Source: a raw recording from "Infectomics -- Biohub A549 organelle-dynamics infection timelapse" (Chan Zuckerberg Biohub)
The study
Live A549 human lung adenocarcinoma cells carrying a fluorescent organelle reporter are imaged in 3D over time on Mantis, a combined label-free and light-sheet microscope, uninfected or infected with Zika or dengue virus.

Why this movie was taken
It is one of six Zika fields (MOI 5, all well B2), collected alongside uninfected and dengue fields to record organelle dynamics during infection. It was not chosen for what it shows and may be uneventful. Top panel: light-sheet fluorescence, green = G3BP1, a cytosolic protein that gathers in stress granules. Magenta is assigned to a viral sensor, but this well shows only background there, so no channel reports which cells are infected. Bottom panel: label-free phase of the same field, one plane. There are 22 frames, 27.8 min apart, from 5 to 14.73 h after infection (taking the archive's time as that of the first frame); 0.190 µm per pixel. Fluorescence is a projection that may not span the cells' full depth, reduced in size, with gamma 0.7 and fixed contrast; the brightest parts can saturate. Bleaching, drift and focus are uncorrected. Fields of one well may overlap, so they are not independent replicates.

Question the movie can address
Do G3BP1 distribution and cell appearance change over these hours of Zika virus exposure, and if so, when and in which cells?

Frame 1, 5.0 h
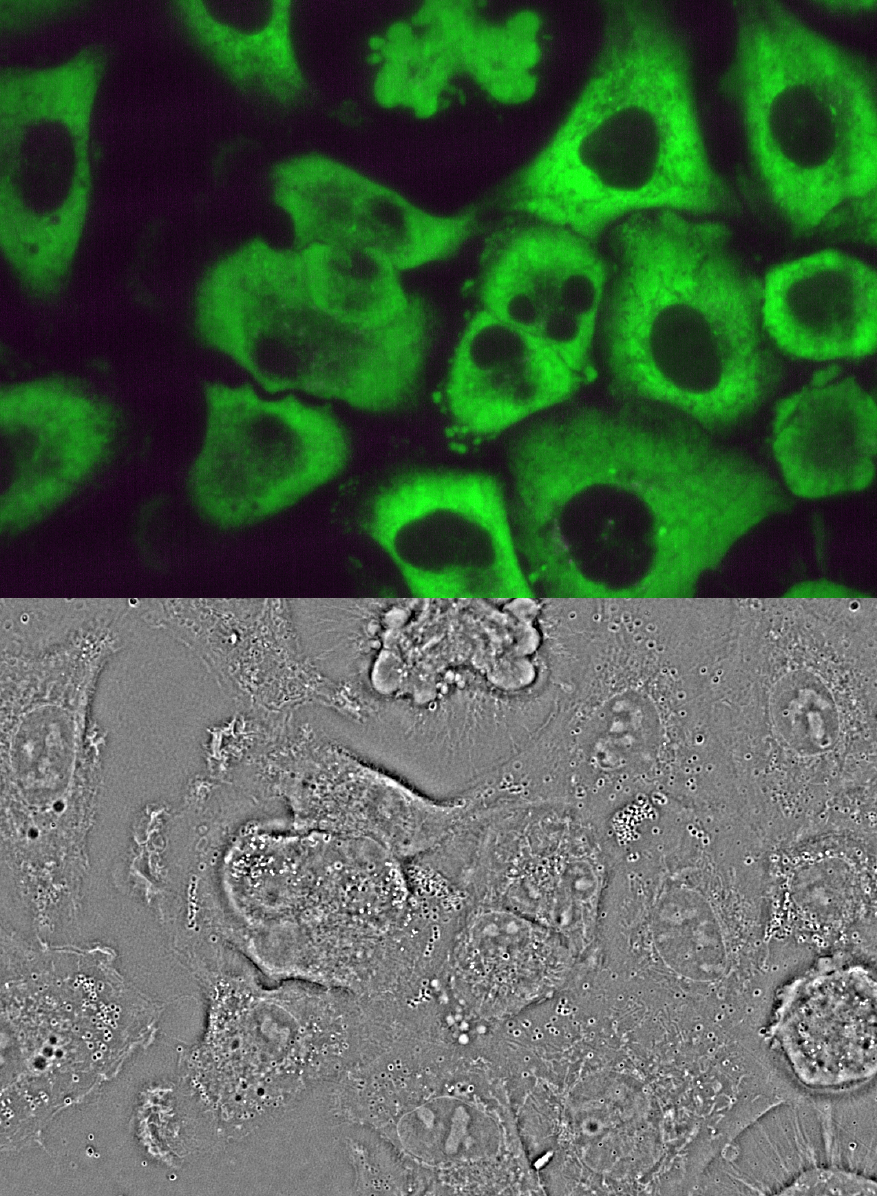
These A549 lung epithelial cells carry their G3BP1 reporter mostly dissolved in the cytosol, the state expected when translation is running. G3BP1 binds RNA; when translation initiation stalls and untranslated mRNA accumulates, it condenses with that mRNA into stress granules. Zika virus replicates its RNA on remodelled ER membranes, and in other studies it often blunts granule assembly and uses G3BP1 itself (PMC6613768). So this movie asks whether exposed cells assemble granules, stay diffuse or deteriorate, although nothing marks which cells are infected.

At 5 h, probably early in viral replication, G3BP1 fills the cytoplasm and is largely excluded from nuclei, most of which show prominent nucleoli in phase. The large cell at the lower edge differs: its nucleus has no clear nucleoli, which could mean its chromosomes are condensing before mitosis. It has a few bright puncta, some over the nucleus; these are too sparse to call a stress response, and some also glow in the empty sensor channel, so may be autofluorescent.

Not every cell is at rest. At the top, a lobed, blebbing cell on retraction fibres, cut by the field edge, lacks a nuclear void, which could mean late division or death. A second cell rounded on retraction fibres is just visible at the lower edge. A rounded cell at the right edge has a soft-edged G3BP1-poor centre and may be entering mitosis or detaching. In the central pair, which sheds or extends small blebs, one cell has three round voids, probably a lobed or fragmented nucleus from faulty division, though vacuoles are possible.

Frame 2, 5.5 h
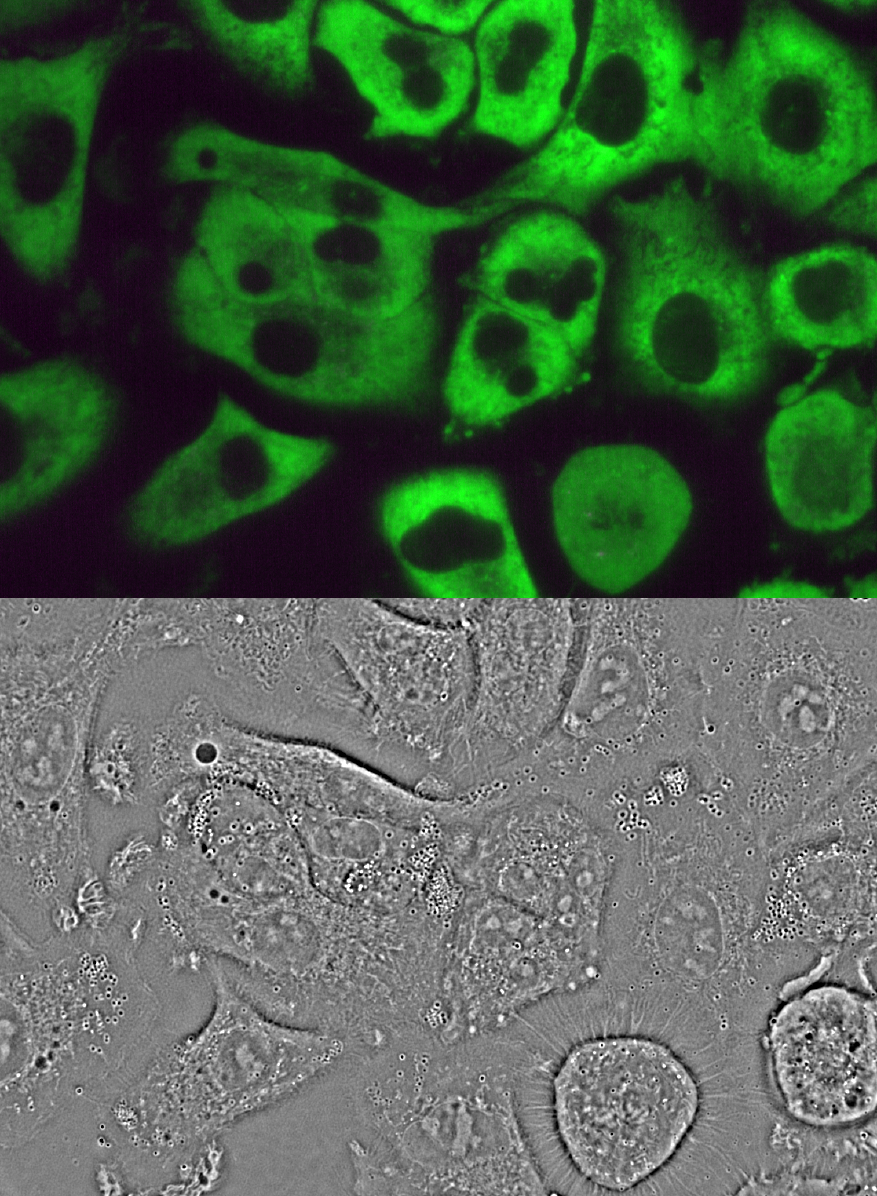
The cell cycle, rather than a stress response, drives the largest changes here. The lobed, blebbing cell at the top was finishing division: two spread cells with lobed nuclear voids now lie there, fitting daughters that have rebuilt their nuclear envelopes and re-excluded G3BP1. This argues against death. A third, similarly bright cell cut by the field edge meets them at a three-way junction, so the division may have been tripolar, with three daughters, though it could be a neighbour that moved in.

The large cell at the lower edge has meanwhile entered mitosis. It has rounded up on radiating retraction fibres, and G3BP1 now fills its former nuclear space, as expected once the envelope breaks down. The small central region still excluding the protein is probably condensed chromosomes, in prometaphase or metaphase. Its earlier puncta did not develop into obvious granules.

In the central pair, two of the upper cell's three voids now look joined and the lower cell shows two; nucleoli visible in phase favour lobed or multiple nuclei over vacuoles. The right-edge cell remains round without dividing, its fate unresolved. Elsewhere G3BP1 stays diffuse, so the field shows no granule response to virus exposure yet.

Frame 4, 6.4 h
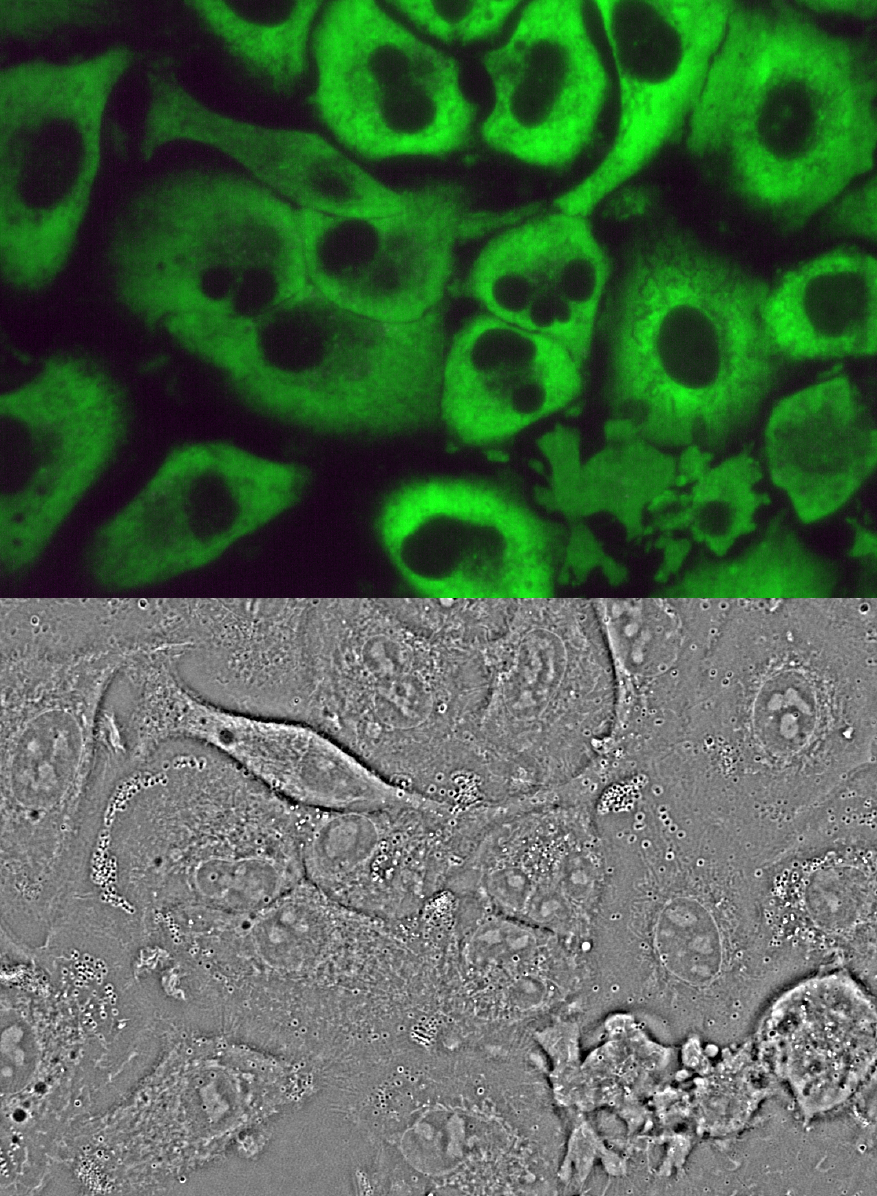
The large mitotic cell has probably gone through anaphase and is now dividing and respreading. By 5.9 h it had rounded further, from about 27 to 18 µm across in this view, with only a faint central zone excluding G3BP1. Now two blebbing bodies lie there, joined by a cluster of blebs, with ragged sheets spreading over ground its retraction fibres had held. Cortical blebbing and fast re-adhesion are typical of mitotic exit, and this resembles the top cell before it resolved into daughters. One body has a round G3BP1-free zone, probably regrouped chromatin or a re-forming nucleus; the other shows none, so death or faulty division remains possible.

The right-edge cell has become angular, suggesting it is regaining adhesion, though its body stays refractile. The central pair has smoother margins, while its multiple voids persist, supporting abnormal nuclei. In the elongated cell, a round G3BP1-free void has faded, but the phase-dark body that matched it persists, so this vacuole or droplet has probably only moved out of the imaged depth.

G3BP1 remains diffuse, without obvious granules.

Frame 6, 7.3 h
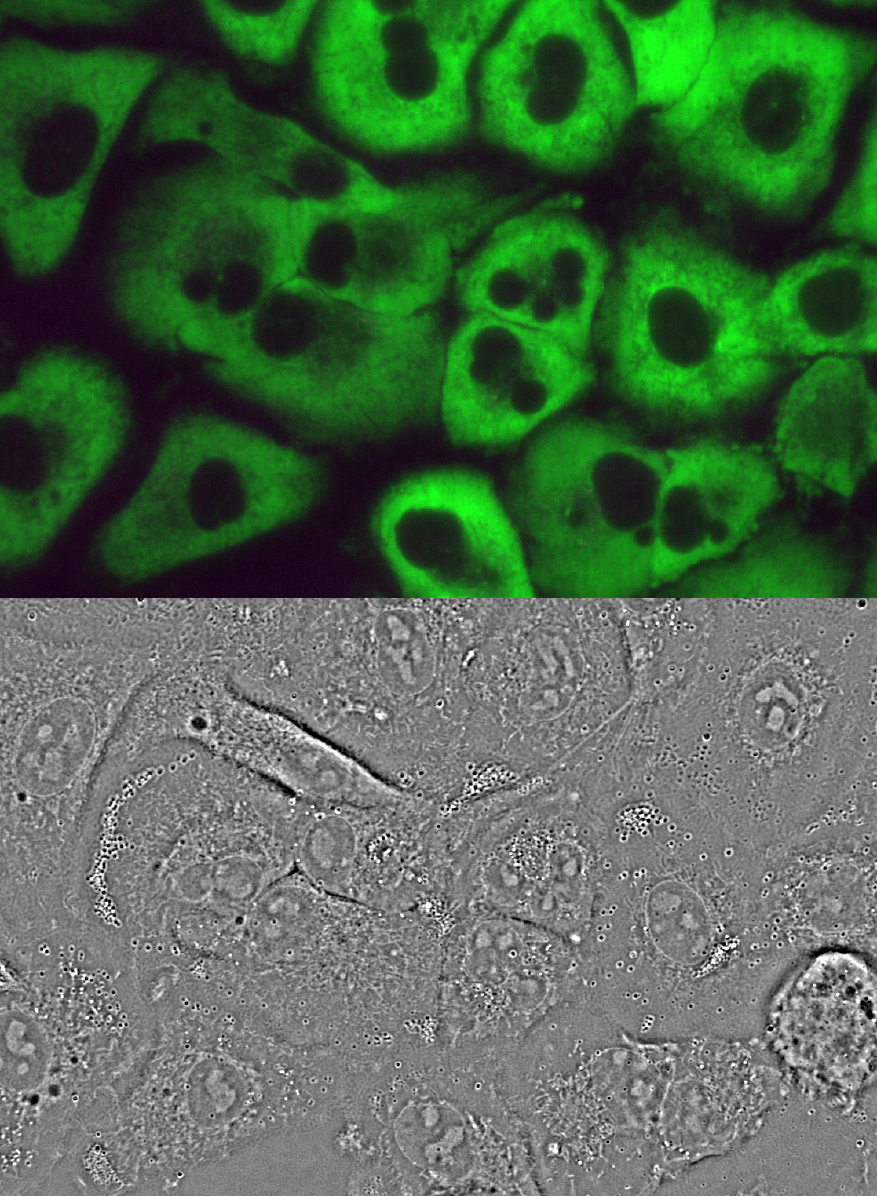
The large cell at the lower edge appears to have divided: by 6.9 h its ragged, blebbing bodies had become two flat daughters sharing a border, and both exclude G3BP1 from large nuclei, so envelopes and nuclear transport have been rebuilt. This rules out early death, although final abscission cannot be seen. Small round voids beside the main nuclei, one still clear in each daughter at 7.3 h, are probably micronuclei from lagging chromosomes, though vacuoles are possible. One daughter has a bright G3BP1 punctum in a G3BP1-poor zone beside its nucleus, probably a local juxtanuclear structure.

At the top, the left daughter has joined the third cell at the field edge. A dark cleft separated them at 6.4 h, cytoplasm bridged it by 6.9 h, and G3BP1 is now continuous around two nuclei. If these are sisters from a tripolar division, this is probably a regressing furrow; overlap in projection is less likely. The right-hand daughter stays separate.

The bright cell beside them withdrew its long tail, which left only a fine strand in phase, fitting rear retraction during migration. In the elongated cell, the void again matches the phase-dark body. The right-edge cell stays refractile and only partly rounded, with a broad, soft-edged G3BP1-poor centre that may be its nucleus out of focus. Apart from the punctum, G3BP1 stays diffuse.

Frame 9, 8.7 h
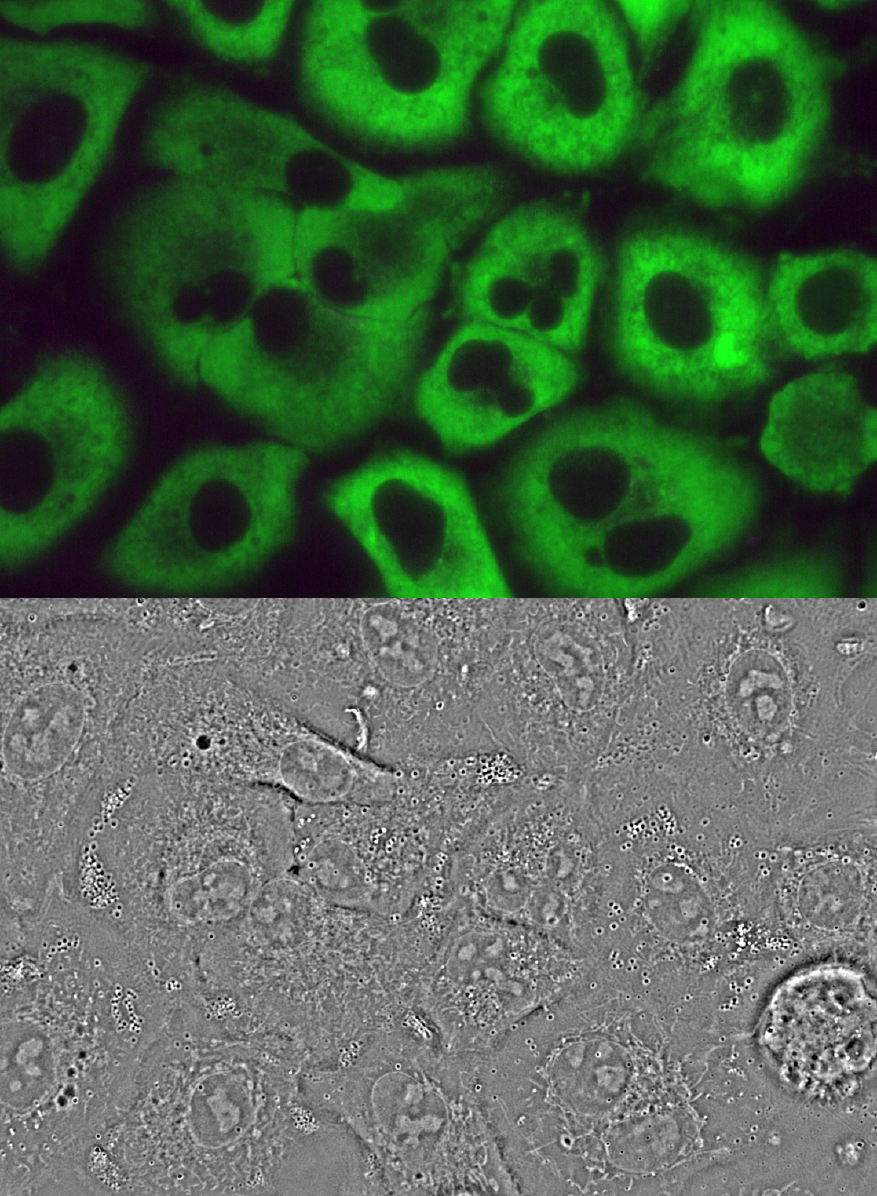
The large cell at the lower edge failed its division: its two daughters have fused back into one binucleate cell. Their dividing border was still present at 7.8 h but had gone by 8.2 h, and G3BP1, previously dimmer in one daughter, is now nearly even around both nuclei, as expected once the cytoplasm mixes. The daughters probably stayed joined by an unsevered bridge and the furrow regressed; chromatin trapped there is a possible cause, consistent with the small micronucleus-like void still beside one nucleus. The G3BP1 punctum seen beside one daughter's nucleus persists at 7.8 and 8.2 h, and by 8.7 h faint spots lie between the two nuclei. They are too few for a stress response. Nothing here ties this to Zika.

Next to the central pair, one cell gained a G3BP1-rich area beside its nucleus. It began at 7.8 h as a band with a straight edge running on from the right-hand neighbour, then became a compact patch by 8.2 h. A single straight-edged patch is unlike scattered stress granules; the neighbour's edge overlapping this cell is the likeliest cause, because the two cells' signals would then add.

The right-edge cell remains rounded with the same dim, soft-edged centre. This could be an out-of-focus nucleus, so a prolonged mitosis is not shown. Elsewhere G3BP1 remains diffuse.

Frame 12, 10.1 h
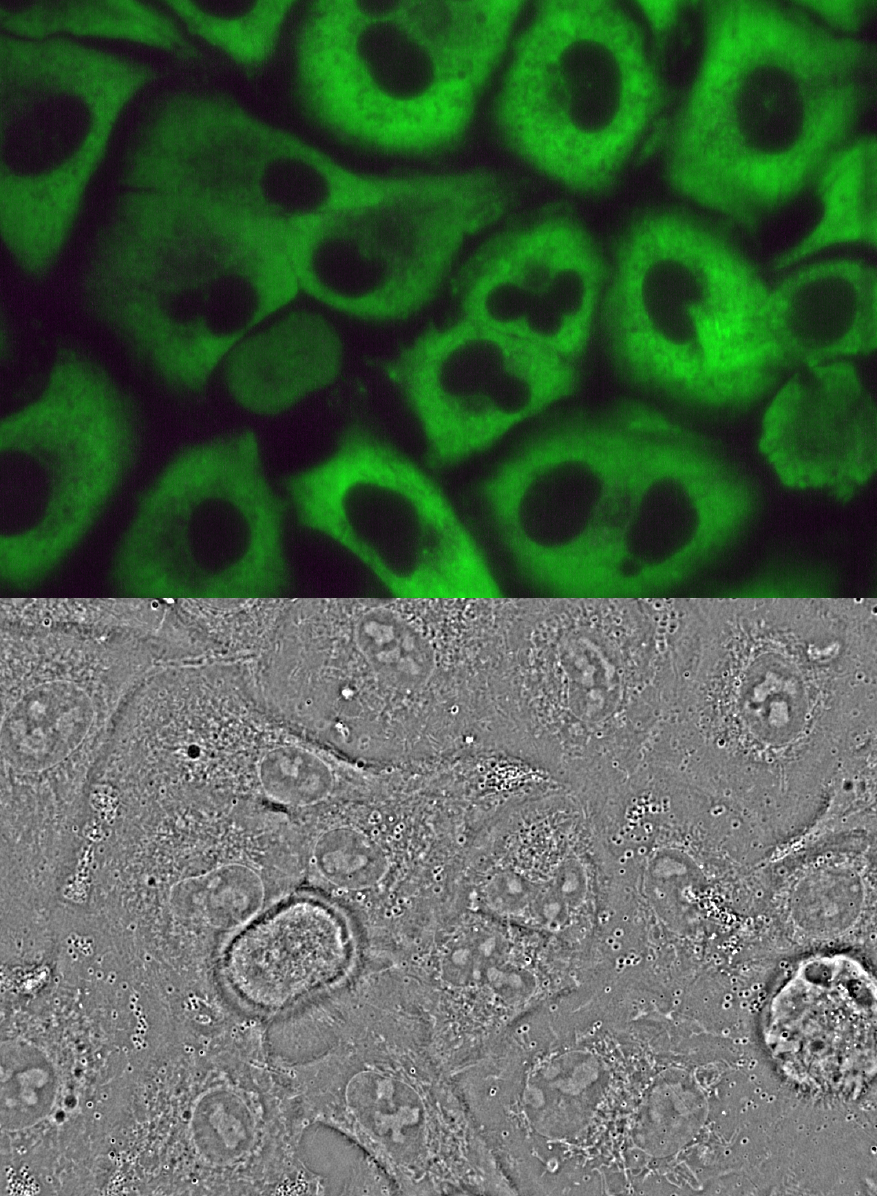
One cell of the dim four-cell island is probably entering mitosis. It was still flat at 9.2 h, had contracted into an angular body with a blurred nuclear void by 9.6 h, and is now a smooth oval with G3BP1 throughout, fitting rounding with nuclear envelope breakdown. Its smooth, bleb-free edge makes death less likely, though detachment remains possible.

Next to the central pair, the cell with the G3BP1-rich patch now has a notched, kidney-shaped nucleus. The patch has broadened and fills the notch, keeping straight edges, and it is about as bright as the two neighbouring cytoplasms added together. So the neighbour's edge is probably sliding over or under this cell and pressing on its nucleus, together with a granular cluster in phase that lies in the notch and had earlier sat at that neighbour's margin. In other studies of A549 cells, Zika replication vesicles do gather on one side of the nucleus, in most infected cells by 24 h (PMC13288479), but one unmarked cell cannot show infection, and a notch can occur without it.

The right-edge cell now has large vacuole-like bodies; its soft, dim centre leaves its nucleus and fate unclear. The binucleate cell keeps both nuclei and its small void. No granule response is visible.

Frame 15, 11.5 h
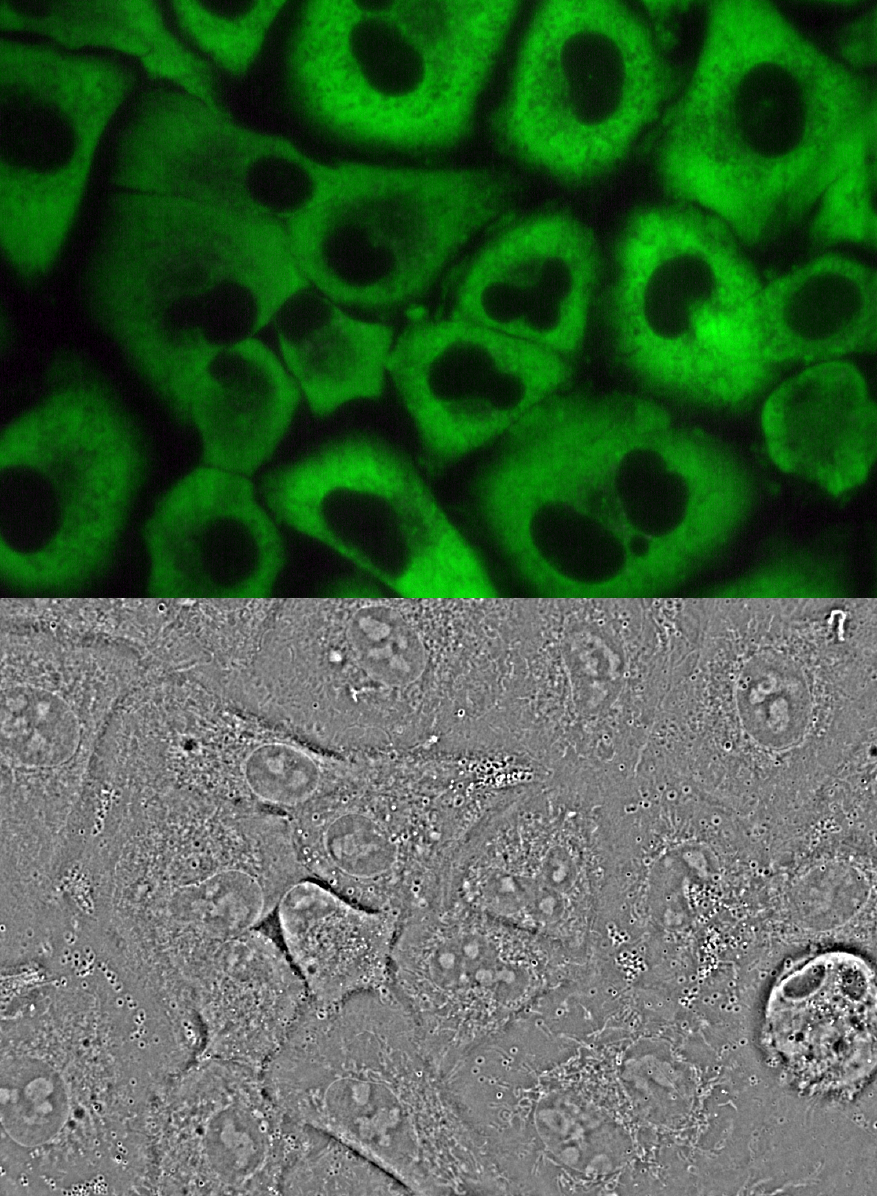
The rounded cell of the dim island was in mitosis, and it has divided, which rules out the detachment I had left open. By 10.6 h it had split into two smooth daughters with faint G3BP1-poor nuclear zones. These voids then sharpened as the daughters spread, fitting rebuilt envelopes that exclude G3BP1, although thinning of the cells also makes nuclei clearer in projection. The lower daughter is nearly flat, while its sister is polygonal and still refractile. From flat cell to two daughters took under 1.5 h, so at least this cell's mitosis is not blocked. The earlier failed division makes me cautious about whether the daughters have fully separated.

In the binucleate cell, both nuclei have turned as a pair, carrying the small void, and one has become lobed. Microtubule motors probably drive this. A few small G3BP1 puncta lie between the nuclei, bright against a G3BP1-poor zone and too sparse for a stress response. The notched cell keeps its patch, and its indentation was deepest at 11.0 h. The right-edge cell remains rounded and vacuolated but retains soluble G3BP1, so its membrane probably has not ruptured. Elsewhere no granules have appeared.

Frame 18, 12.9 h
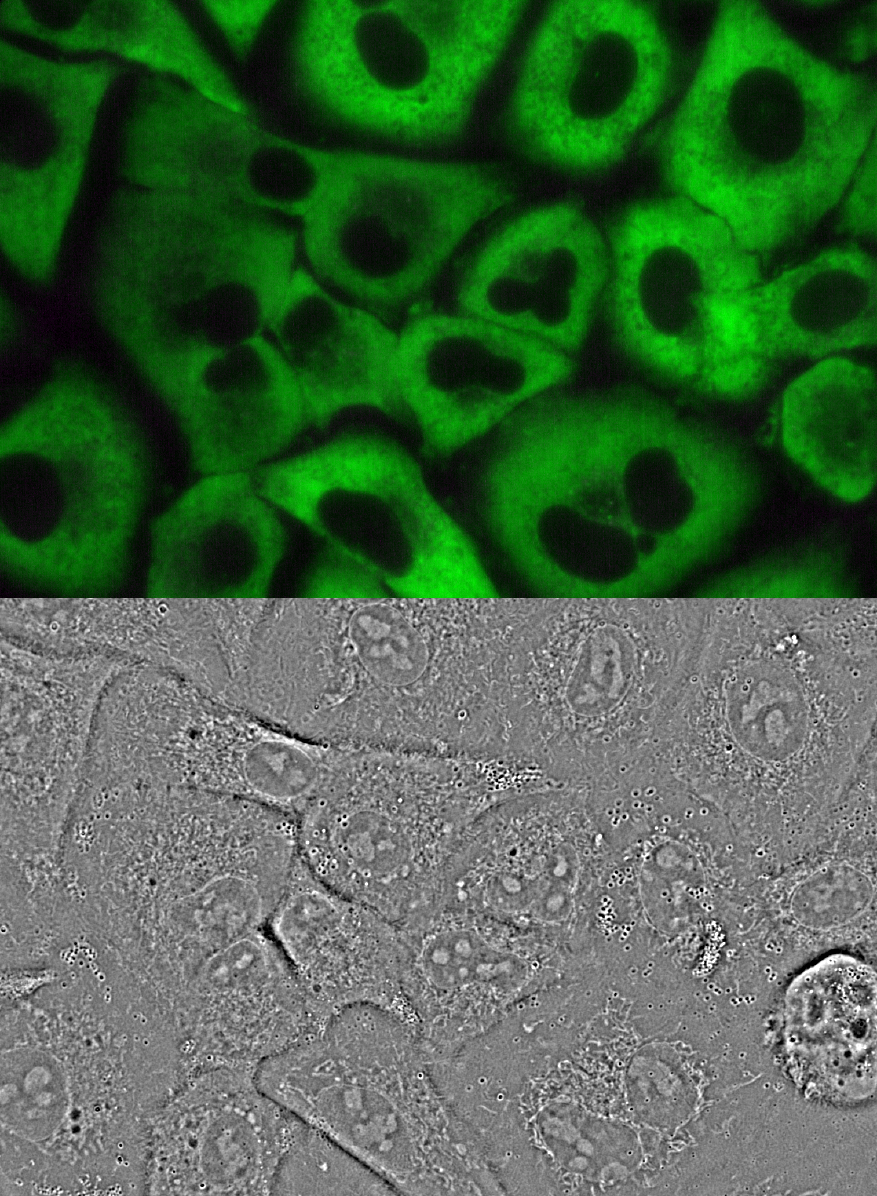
The recent division has held so far: the slower daughter has now flattened against its neighbours, and nucleoli are clear in both nuclei. Together with the G3BP1-free nuclei, this fits return to interphase, though an unsevered bridge cannot be excluded.

In the notched cell, the indentation has become shallower, although the G3BP1-rich patch persists toward the right-hand neighbour and the granular cluster has gathered below the nucleus. So the dent was probably reversible pressure from the overlapping neighbour and the moving cluster, which weakens the case for a fixed viral factory.

The right-edge cell is still active. Its large vacuoles were most prominent at 11.9 h, when they excluded G3BP1 sharply, and look smaller now; a thin process seen beside it at 12.4 h has gone, probably its own retracted protrusion. It remains rounded, so decline is not settled.

The binucleate cell keeps its few G3BP1 puncta between its nuclei, inside a G3BP1-poor zone. Uninfected cells in this experiment carry similar spots beside their nuclei, so these need not reflect virus or stress and may mark the centrosome region. Elsewhere G3BP1 stays diffuse.

